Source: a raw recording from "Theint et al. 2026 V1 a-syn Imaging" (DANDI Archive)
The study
The authors inject primary visual cortex (V1) of Thy1-jRGECO1a mice with alpha-synuclein pre-formed fibrils, which seed aggregates, or a control solution. They image the awake mice through a cranial window over the following months, as a model of early Lewy body dementia.

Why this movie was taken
It is one of many recordings collected to compare spontaneous and visually evoked activity. Here the awake, head-fixed mouse faces a black screen, with no visual stimulus, 5 months after injection; the file does not say which injection. Two-photon imaging, upper layers of V1, 63 µm deep. jRGECO1a brightens in neurons and their processes when they fire; it does not report aggregates. Left: fluorescence, fixed contrast. Right: same field, dF/F against each pixel's 30th percentile in this clip, 0% black to +60% white; faint flickering grain is photon noise. Pixels 1.1 µm. The clip is 59.6 s (150 frames, 0.4 s each), taken from raw frames 1979-2578 of 3000 at 10 Hz. Four-frame averaging and smoothing blur brief events. Sideways motion was aligned; motion in depth and bleaching were not corrected. The clip was not chosen for its content and may be uneventful.

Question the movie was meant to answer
What spontaneous activity, if any, occurs in this field, where and when?

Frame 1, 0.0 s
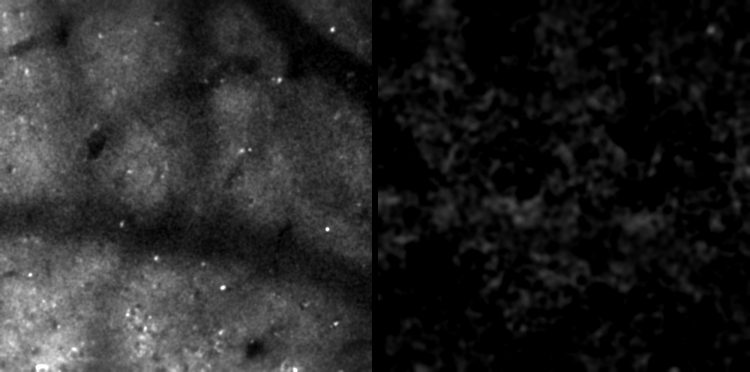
At 63 µm, this field lies in layer 1 of V1, a sheet of neuropil with few cell bodies. In mouse cortex, the apical tufts of pyramidal neurons spread here and receive long-range feedback, thalamic and neuromodulatory input, while local inhibitory axons restrain them. The diffuse jRGECO1a haze is probably many such dendrites and axons, too fine to separate. When they fire or their dendrites spike, calcium enters and the indicator brightens. Blood vessels carry no indicator, so the broad dark bands are probably pial vessels shadowing the tissue and the small dark ovals vessels cut across. The sharp bright puncta could be indicator packed into lysosomes, lipofuscin or bright process cross-sections; they cannot be read as aggregates.

With a black screen, the recording probes what the circuit generates without patterned visual drive, including any changes with locomotion or arousal. One mouse of unstated injection cannot reveal an effect of synuclein.

The neuropil is now near its resting level: dF/F shows only weak, patchy elevation and no distinct active dendrite or soma. The slightly raised patches along the large vessel band may be low-level neuropil activity, but small depth shifts or vessel diameter changes could produce them too.

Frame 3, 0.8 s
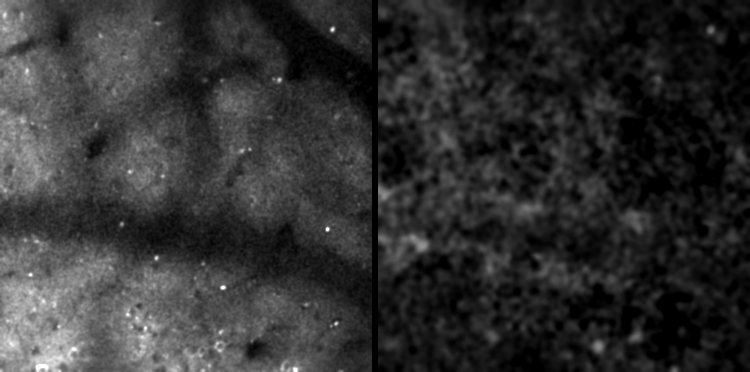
The layer 1 neuropil rises together above baseline while two small sites respond more strongly. The shared jRGECO1a signal climbs in both 0.4 s steps to about 4-9% above the large vessel and 3-5% below it, far under the +60% ceiling. If neural, many tuft branches and axons are probably each gaining a little calcium. In other work, layer 5 tuft signals in V1 increase with running (PMC6974354), but movement and arousal are not measured here. The haze crossing the vessel does not argue for tissue movement: the band is a shadow over labelled tissue, so that tissue can rise by a similar fraction.

One local signal is a spot at the vessel's lower margin. The other is a small ring-shaped profile below the vessel, which brightens by about a third around its whole outline while the bright punctum beside it barely changes. A shift in depth should alter both, so calcium entering that structure is the better explanation; its shape would suit a small cell body with an indicator-poor nucleus.

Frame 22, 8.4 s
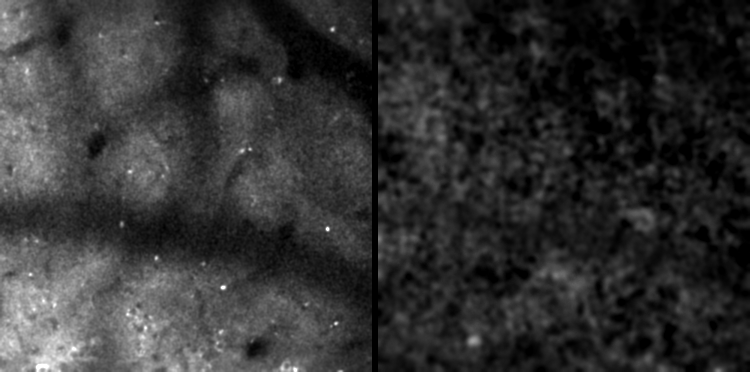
The layer 1 neuropil swings slowly as a whole, and single small sites fire on top of it. The shared jRGECO1a signal peaks near 2.4 s, is nearly gone by 3.6 s, reaches about 8-12% below the large vessel at 4.4 s, falls to baseline at 5.6 s and stays at roughly 5-10% from 6.4 to 8.4 s, apart from a dip at 8.0 s. Swings shared over this whole field would fit many tuft branches and axons varying together.

Below the vessel, beside the dim strip of a branch vessel, two sites about 30 µm apart rise above the haze. One jumps to about 45% at 6.4 s and fades over the next second. The other goes from 6% to 54% between 6.4 and 6.8 s, then to 30% and 12%. A rise within one step followed by a slower decline is how calcium enters and clears from a neuron or process. The non-fluorescent vessel profiles keep nearly the same contrast and steady puncta keep their brightness, so a large depth shift is unlikely, although a small one could go unnoticed.

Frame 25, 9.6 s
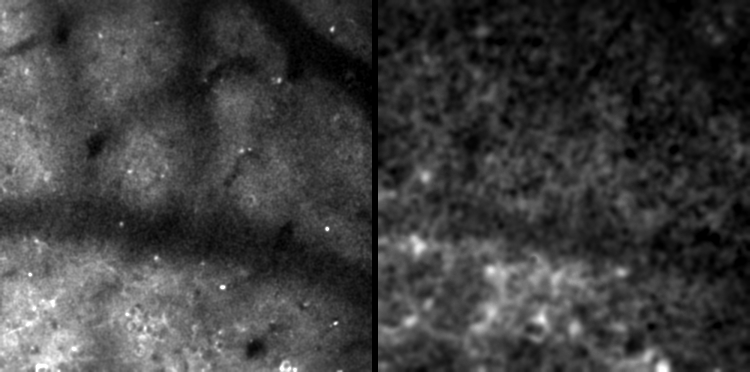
The layer 1 neuropil falls quiet, then fires together in the strongest event so far. At 8.8 s a small ring-shaped profile in the tissue above the large vessel brightens by about a quarter while the field is near baseline. At 9.6 s jRGECO1a rises within one 0.4 s step to about 16-20% below the vessel and 9-10% above it. Tissue under the vessel shadow rises by about 18% too; it only looks dimmer because dF/F is damped where the tissue is dark.

The haze has structure inside it. Thin branching lines appear below the vessel, a spot at its lower margin reaches about 60%, several compact sites reach about 50%, and a ring-shaped profile at the lower edge of the field gains about 55%. This pattern suits calcium entering many tuft branches and axons and a few larger compartments together. The steady bright puncta change by only about 2% and the dark profiles keep their outlines, so a jump in depth large enough to cause this is unlikely. In other work, movement can drive V1 neurons and also shift the brain, so a small motion contribution remains possible.

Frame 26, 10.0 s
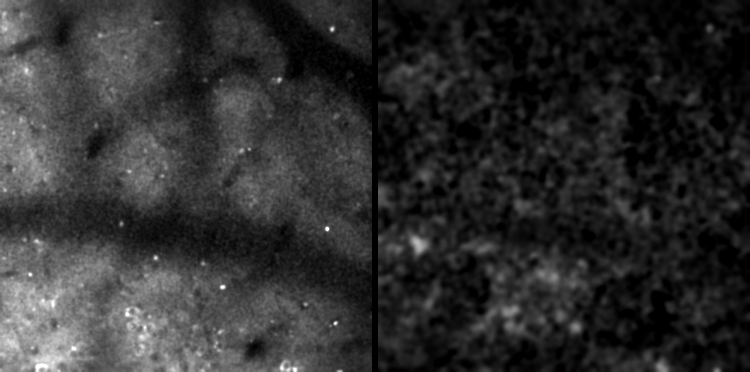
The shared event in the layer 1 neuropil decays, while several local sites decay more slowly. Below the large vessel the jRGECO1a haze drops from about 16-20% to 5-8% in one 0.4 s step, and above it from about 9% to 4-5%. Such a fall is fast but within the indicator's range: in Thy1-jRGECO1a mice, signals in V1 cell bodies halved within 110-180 ms after visual responses (PMC6181368).

The compact sites lag behind. The spot at the vessel's lower margin goes from about 60% to 45%, the ring at the lower edge of the field from 55% to 30%, and a site among the small rings from 49% to 33%. Calcium probably stays longer in those compartments, or they fired for longer. A return of the tissue to its former depth should make them all drop together, and the steady puncta and dark profiles show no such return. A small movement accompanying the event cannot be excluded.

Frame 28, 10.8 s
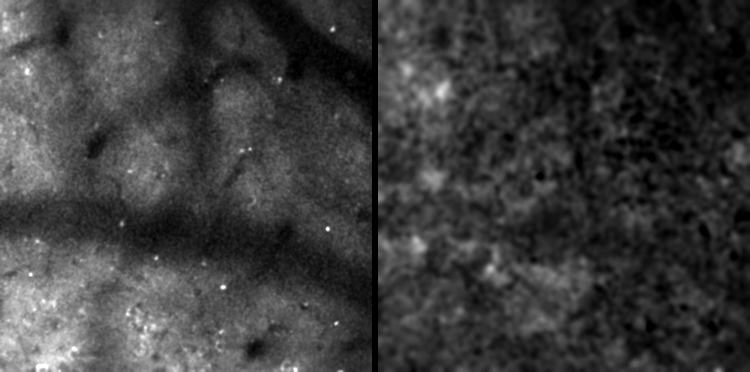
The layer 1 neuropil brightens a second time, now most strongly above the large vessel and on the side away from the diagonal vessel. There the shared jRGECO1a signal climbs over two 0.4 s steps from about 5% to 18%, while the tissue below gains less and reaches about 9-12%. The different centre of this rise argues against a simple repeat of the 9.6 s event and suggests that another set of tuft branches and axons is active.

The brightest new signal, far above the vessel, rises from about 24% to 53% in one step as a patch tens of micrometres across, with no sharp structure in it. It is best read as a cluster of fine processes gaining calcium together, though one averaged frame leaves this tentative. The spot at the vessel's lower margin stays near 40%, so that site has now been active for more than a second, while the ring at the lower edge of the field keeps decaying, to 8%. The vessel profiles show no consistent change in contrast that would mark a new plane.

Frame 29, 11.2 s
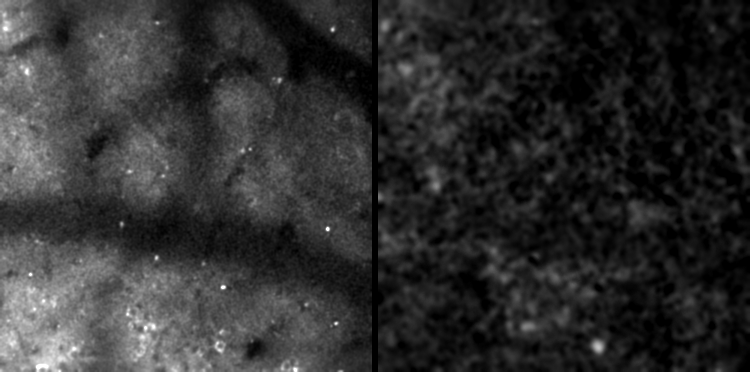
The second rise in the layer 1 neuropil is decaying, and one small ring-shaped profile fires as it does. Above the large vessel the shared jRGECO1a signal falls by roughly half in this 0.4 s step, to about 3-10%, and below it to about 4-8%, so the haze is weakened but not gone. The large patch from 10.8 s drops from about 53% to 23%, as calcium clearing from many fine processes would. A fainter patch between it and the vessel reaches about 37%.

The one strong new signal, well below the vessel, is a ring about 9 µm across that was already visible and now brightens by about 45% around its whole outline. The bright punctum next to it stays the same. Movement into focus should not change one and spare the other, so the ring is probably a compartment whose calcium has just risen. Its size and hollow centre suit a small cell body, though a swollen process could look alike.

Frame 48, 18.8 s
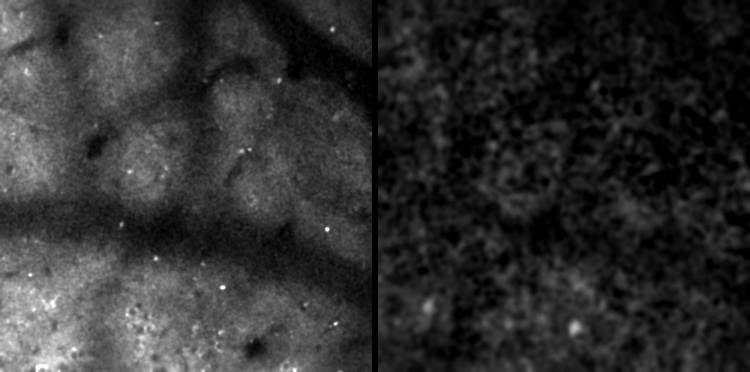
The layer 1 neuropil alternates between quiet and weak shared rises, and several small sites fire and decay. At 11.6 s a spot above the large vessel, on the site that lit at 8.8 s, gains about half and fades. The field is quiet by 12.4 s, rises slowly to about 6-11% at 14.8 s and is near baseline again at 15.6 s. A compact spot far above the vessel reaches about 54% at 15.2 s and is gone by 16.4 s.

From 17.6 s the tissue below the vessel rises by about 7-10%. A slanted streak there jumps to 45% in one step, then declines through 28, 24 and 20% by 18.8 s; this slow fading along a line suits calcium in a dendrite or axon segment. A compact site among the small rings, which was also active at 9.6 s, reaches 58% at 18.0 s and is still near 49% at 18.8 s, so it outlasts any single displacement of the tissue. A newer spot on the other side reaches 36%. Steady puncta and vessel profiles show no matching change in depth.

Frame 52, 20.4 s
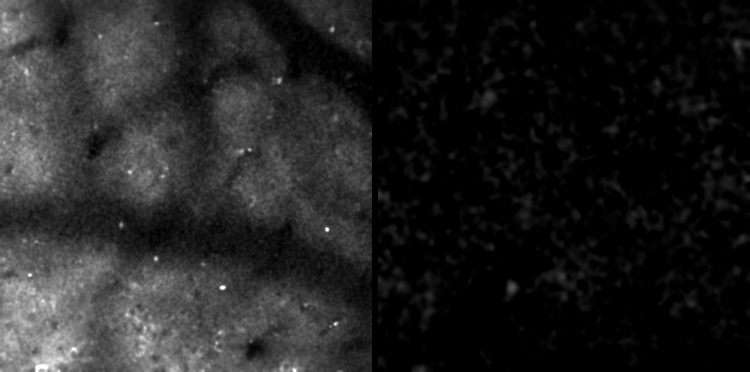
The layer 1 neuropil stays weakly raised until 20.0 s, then falls by about 3-9 percentage points to just under its usual low level in one 0.4 s step, on both sides of the large vessel. Such a weak signal can vanish this quickly if many tuft branches and axons stop together, because the indicator clears within a fraction of a second in these mice. The tissue shows no matching depth shift: steady puncta and dark vessel profiles look the same before and after.

The local sites fade in steps. The one among the rings drops from about 49% to 23% by 19.2 s and then merges with the background. The newer spot on the other side goes from 36% through 22% and 16% to 9% by 20.0 s, a gradual decline that favours calcium clearing from a small process. One spot at 20.4 s, beside the other group of rings, stands out mainly because its surroundings darken; it rises only from about 14% to 21% and may be no more than a steady structure against a dimmer background.

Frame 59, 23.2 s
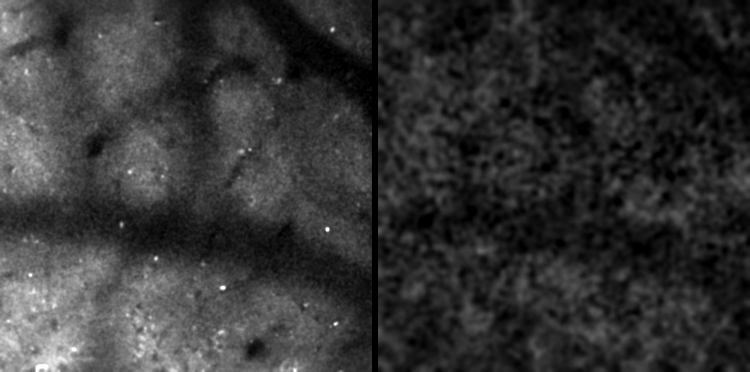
The layer 1 neuropil goes through two weak, shared rises separated by a return to near baseline. It is quiet through 20.8 s. The jRGECO1a signal then builds over 21.2 and 21.6 s to about 3-9%, is low again at 22.4 s, and climbs in two steps to about 8-10% at 23.2 s. The latest rise is nearly equal above and below the large vessel and under its shadow; the vessel bands look dimmer only because dF/F is damped in dark tissue. A stepwise build-up over the whole field suits many tuft branches and axons gaining a little calcium together. The steady puncta and vessel profiles do not change with it, so movement in depth is a weaker explanation.

One spot beside the small rings nearest the dark oval below the vessel stays at about 20-29% from 21.6 to 22.4 s, while the surrounding haze falls, and drops to about 14% at 22.8 s. Its independence from the haze favours calcium in a small local compartment.

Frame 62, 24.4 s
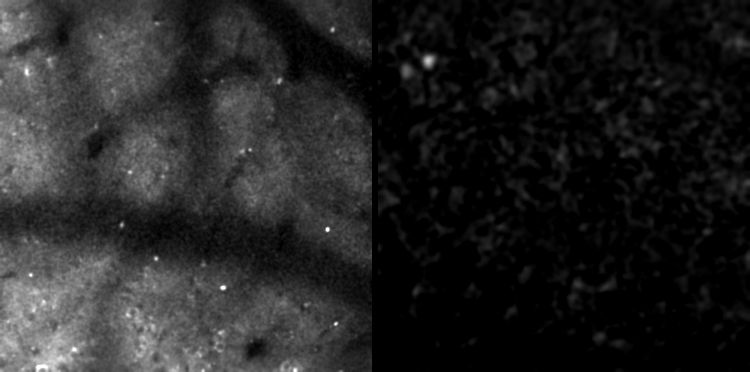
The shared rise in the layer 1 neuropil fades over about 1.2 s. The jRGECO1a haze falls from about 8-10% at 23.2 s to 3-7% at 23.6 s, is mostly 1-6% at 24.0 s, and by 24.4 s is about 1% above the large vessel and 2-4% under the usual low level below it. A gradual decline after a stepwise build-up is what calcium clearing from many tuft branches and axons would look like, so it modestly supports the neural reading. The dark profiles above the vessel keep their contrast, giving no sign that the tissue changed depth at the last step.

Local sites fire out of step with the haze. Beside the dark oval below the vessel, the site active at 22.0 s jumps from about 19% to 47% at 23.6 s and falls through 17% to 8%, brightening around a hollow, ring-like outline. Far above the vessel, a spot reaches about 50% at 24.4 s, on the same site as the one at 15.2 s, and a weaker one lies on a punctum nearby. Firing of the same site twice suggests a small active process.

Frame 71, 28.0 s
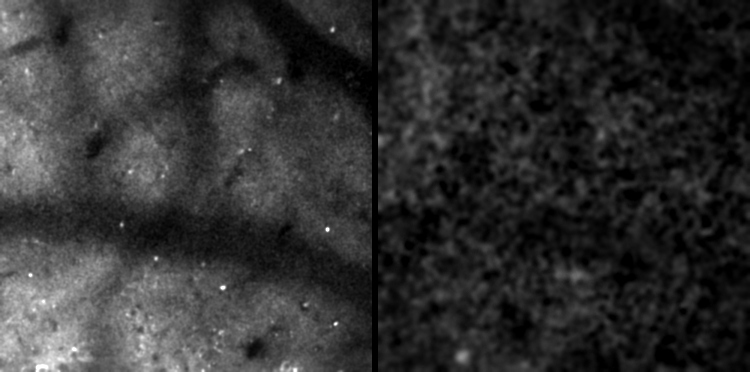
The layer 1 neuropil is mostly quiet, with two brief shared rises near the end rather than one slow build-up. The jRGECO1a signal stays within a few percent of baseline through 26.8 s. At 27.2 s the tissue below the large vessel rises to about 6-8% while the tissue above gains only 2-3%; one step later both are at or below baseline, and at 28.0 s the whole field is up by about 5-10%. Separate, single-step rises centred in different places could be short volleys in different sets of tuft branches and axons. A slow drift of the tissue would not produce them, but a brief, small movement could.

The brighter spot far above the vessel outlasts the 24.4 s haze: it is near 50% there, about 29% at 24.8 s, 41% at 25.2 s and gone by 25.6 s. Two peaks at one point while the field is quiet make repeated firing of a small process likely. A brief spot at 24.8 s lies on one of the small rings. The spot near the lower edge at 28.0 s has grown since 27.2 s but is too new to judge.

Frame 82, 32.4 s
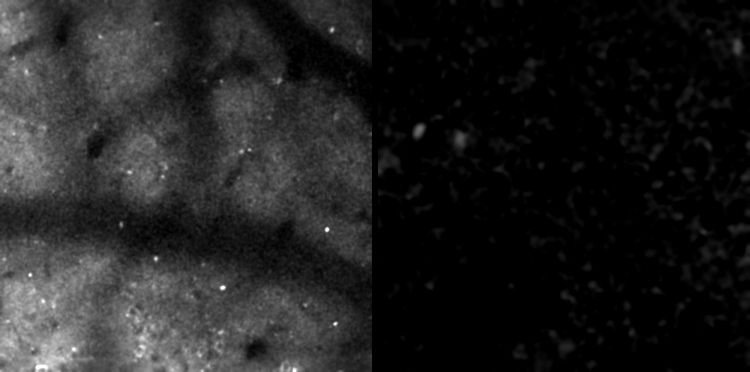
The layer 1 neuropil rises in several weak waves while small sites fire, then ends at its lowest level so far. The haze from 28.0 s is gone one step later. It returns to about 4-8% at 29.2 s and 5-12% at 30.0 s, is strongest below the large vessel at 31.6 s, and by 32.4 s jRGECO1a is 2-5% under the usual low level nearly everywhere. Tuft branches and axons falling quiet together could explain this; more blood absorption could add to it. The vessel profiles and steady puncta show no clear depth shift.

At 28.8 s one ring-shaped profile below the vessel brightens by about 30% around its outline while the dark hole beside it is unchanged. A short streak just above the vessel reaches 42-48% at 29.2-29.6 s and fades through 29% to about 20% by 30.4 s, as calcium in a dendrite or axon would. The spot at the vessel's lower margin reaches 51% at 30.0 s, and the site far above the vessel, active at 24.4 s, reaches 44% at 30.4 s. At 32.4 s, with the field dark, the ring-shaped profile active at 8.8 s brightens again, and so does a spot bordering the dark oval.

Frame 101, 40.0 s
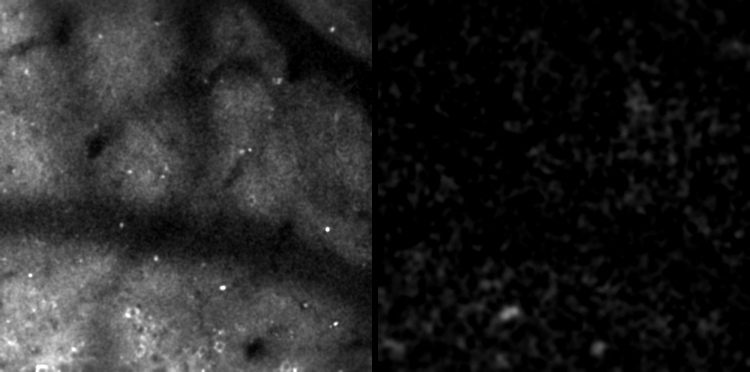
A small site at the large vessel's lower margin gives the strongest local signal so far, while the layer 1 neuropil around it stays nearly quiet. Its jRGECO1a signal rises to about 39% at 38.0 s and 83% at 38.4 s, and is mostly gone by 38.8 s. The surrounding haze is under 5%, and this site was also active at 9.6 and 30.0 s, so a dendrite segment, axon or small cell part firing strongly is the best explanation. In the same frame a ring-shaped profile well below the vessel brightens by over a third.

The shared signal stays at or below its low level until 34.0 s, apart from the ring still lit at 32.8 s and the spot beside the dark oval, which lasts to 33.2 s. It rises weakly at 34.4-34.8 s, dips at 35.2-35.6 s, and reaches about 5-9% at 36.8 s, more strongly below the vessel, when a compact body among the lower rings gains 41% and fades. Many tuft branches and axons may be varying together.

At 40.0 s two rings below the vessel brighten. Both were already visible, and the vessel profiles show no change, so calcium is likelier than movement into focus.

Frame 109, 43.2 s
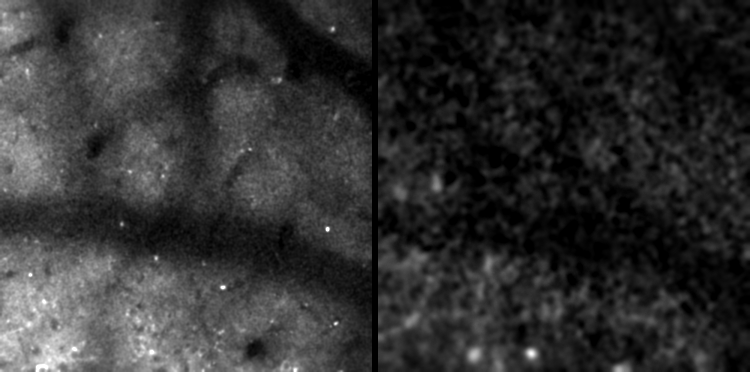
The layer 1 neuropil falls quiet and then rises broadly again, with strong small sites inside the rise. A ring below the large vessel, lit at 40.0 s, peaks at 40.4 s and is dark by 40.8 s. The field is low through 42.4 s. During this quiet, at 42.0 s, a ring-shaped profile above the vessel lights up whole by about 44%, then fades to 24%. It is the ring active at 8.8 and 32.8 s, so a small cell body firing now and then is plausible. Two spots at 41.6 s, far below, are brief.

At 42.8 s jRGECO1a rises by about 8-10% below the vessel and 2-6% above; at 43.2 s it is 9-12% and 4-7%. The rise lasts two steps, as calcium in many tuft branches and axons could. Among the lower rings, a compact body that was absent at 42.4 s stands at about 60% in both frames while the dark hole beside it stays dark. A second site grows to about 41%. Fine detail in the lower tissue changes more here than usual, but steady puncta and vessel profiles do not, so active structures, perhaps with a little movement, explain this better than movement alone.

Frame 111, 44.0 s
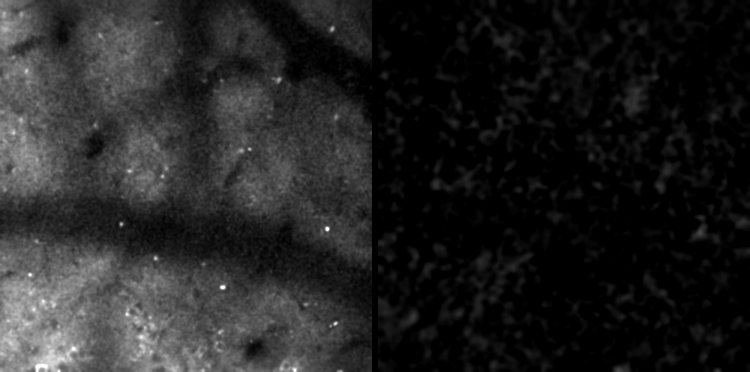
The broad rise in the layer 1 neuropil ends within 0.8 s. The jRGECO1a haze falls from about 9-12% to 2-4% below the large vessel at 43.6 s and is near baseline almost everywhere by 44.0 s. This two-step decline fits calcium clearing from many tuft branches and axons, and the slanted dark profile above the vessel keeps its contrast along its whole length.

The local sites decline in steps as well. The compact body among the lower rings, near 60% at 43.2 s, falls to 24% and then 9%, a decay in step with calcium leaving a small compartment. A spot just above the vessel, near the dark oval, follows its own course: about 36% at 43.2 s, a peak of 50% at 43.6 s while the haze is already falling, and only a trace at 44.0 s. No obvious structure sharpens there, so a small process probably gained and cleared calcium. The two sites peaking at different times argues against one movement of the tissue producing both.

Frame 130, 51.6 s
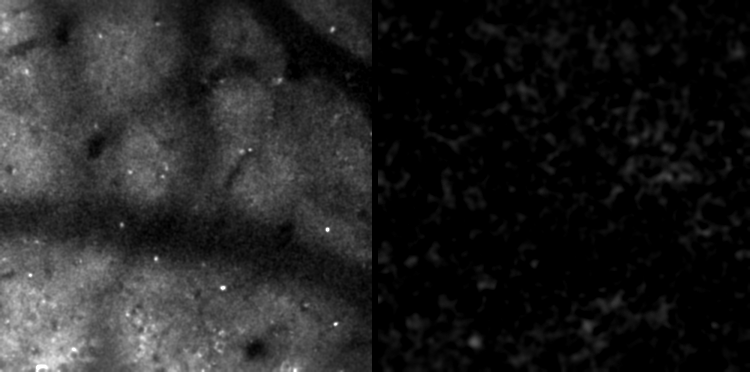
The layer 1 neuropil passes through more weak shared rises, and several sites fire again. The compact body among the lower rings reaches 44% at 44.4 s and decays through 36% to 11%. The spot at the large vessel's lower margin gains about 20% at 45.2 s and again at 46.0-46.4 s, then 42% at 48.0-48.4 s and 25% at 48.8 s, and is gone by 49.2 s. Repeated rise and decay at one point makes it a good candidate for an active process. Below the vessel the haze reaches about 8-10% at 48.8 s.

A curved band then brightens, about 25-30 µm wide below the vessel. It builds from 48.4 s, peaks near 23% at 49.6 s and is gone by 51.2 s. By 50.0 s a thinner continuation crosses the vessel and runs on above it, over 250 µm from end to end, with the upper part lighting about 0.4-1 s later than the lower. Below and above, it follows the dimmest line of strips that are probably the shadow of one smaller vessel. That width and course suit a vessel that narrowed or absorbed less light better than a single dendrite, though processes running along it could contribute. A compact spot inside it, at 57%, may be a separate active process.

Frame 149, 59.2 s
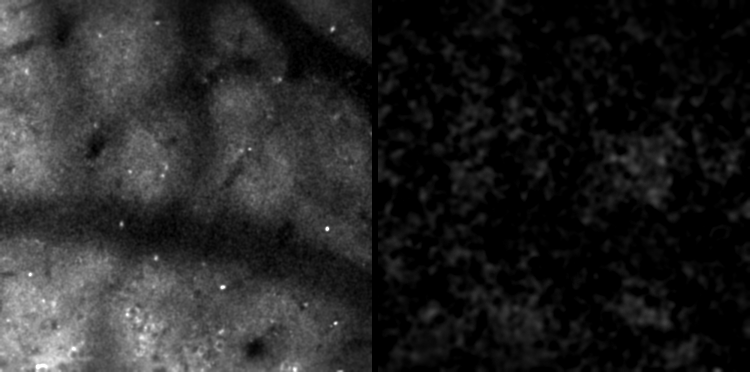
The layer 1 neuropil reaches its lowest level of the clip and then rises weakly once more. A brief rise at 52.0 s is followed by a trough at 53.2-54.4 s, when jRGECO1a is about 4-7% under its usual low level on the brighter side of the tissue. At 52.4 s, as the field darkens, the ring-shaped profile above the large vessel brightens again by about a quarter. The haze recovers to about 4-6% below the vessel at 56.8 s, is gone by 58.0 s and barely returns at 59.2 s. Many tuft branches and axons could be quietening and recovering together; bleaching, slow drift or blood absorption could deepen the trough.

Small sites fire during the recovery. One far below the vessel reaches 38% at 56.8 s, then 30% and 10%. The spot at the vessel's lower margin peaks near 48% at 57.6 s, after the haze has passed, and fades at 58.0 s. A patch beside the slanted profile stays a few percent above its surroundings, too weakly to interpret. The slanted profile itself does not change measurably, so these signals need no shift in depth. The spontaneous activity here is best described as small, brief local events on a weak shared background.

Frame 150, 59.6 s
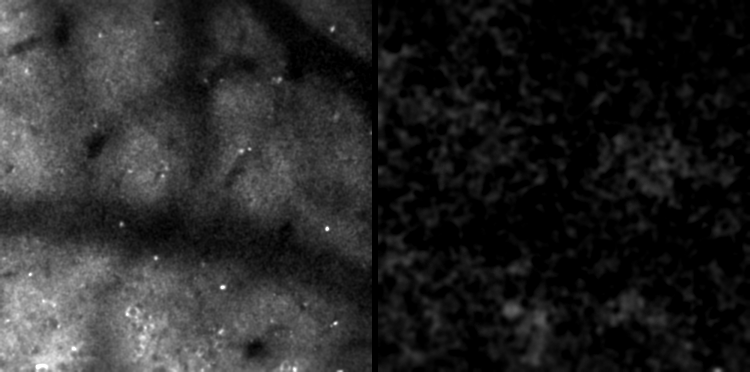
The layer 1 neuropil stays near its low level as the clip ends, and the only distinct new signals are two small spots below the large vessel. The stronger is a ring-shaped profile that was already visible and now brightens by about 23% around its whole outline, while the dark hole beside it stays the same. The same ring brightened at 28.8 and 40.0-40.4 s and then faded, so another small calcium rise, perhaps in a small cell body, is likelier than movement into focus. The other spot lies beside neighbouring rings.

The slanted dark profile above the vessel keeps its usual contrast, which gives no sign of a new plane. The patch beside it is weaker and remains too faint to interpret. The clip ends before the ring could show a decay, so this last event is less certain than the earlier ones at the same place.

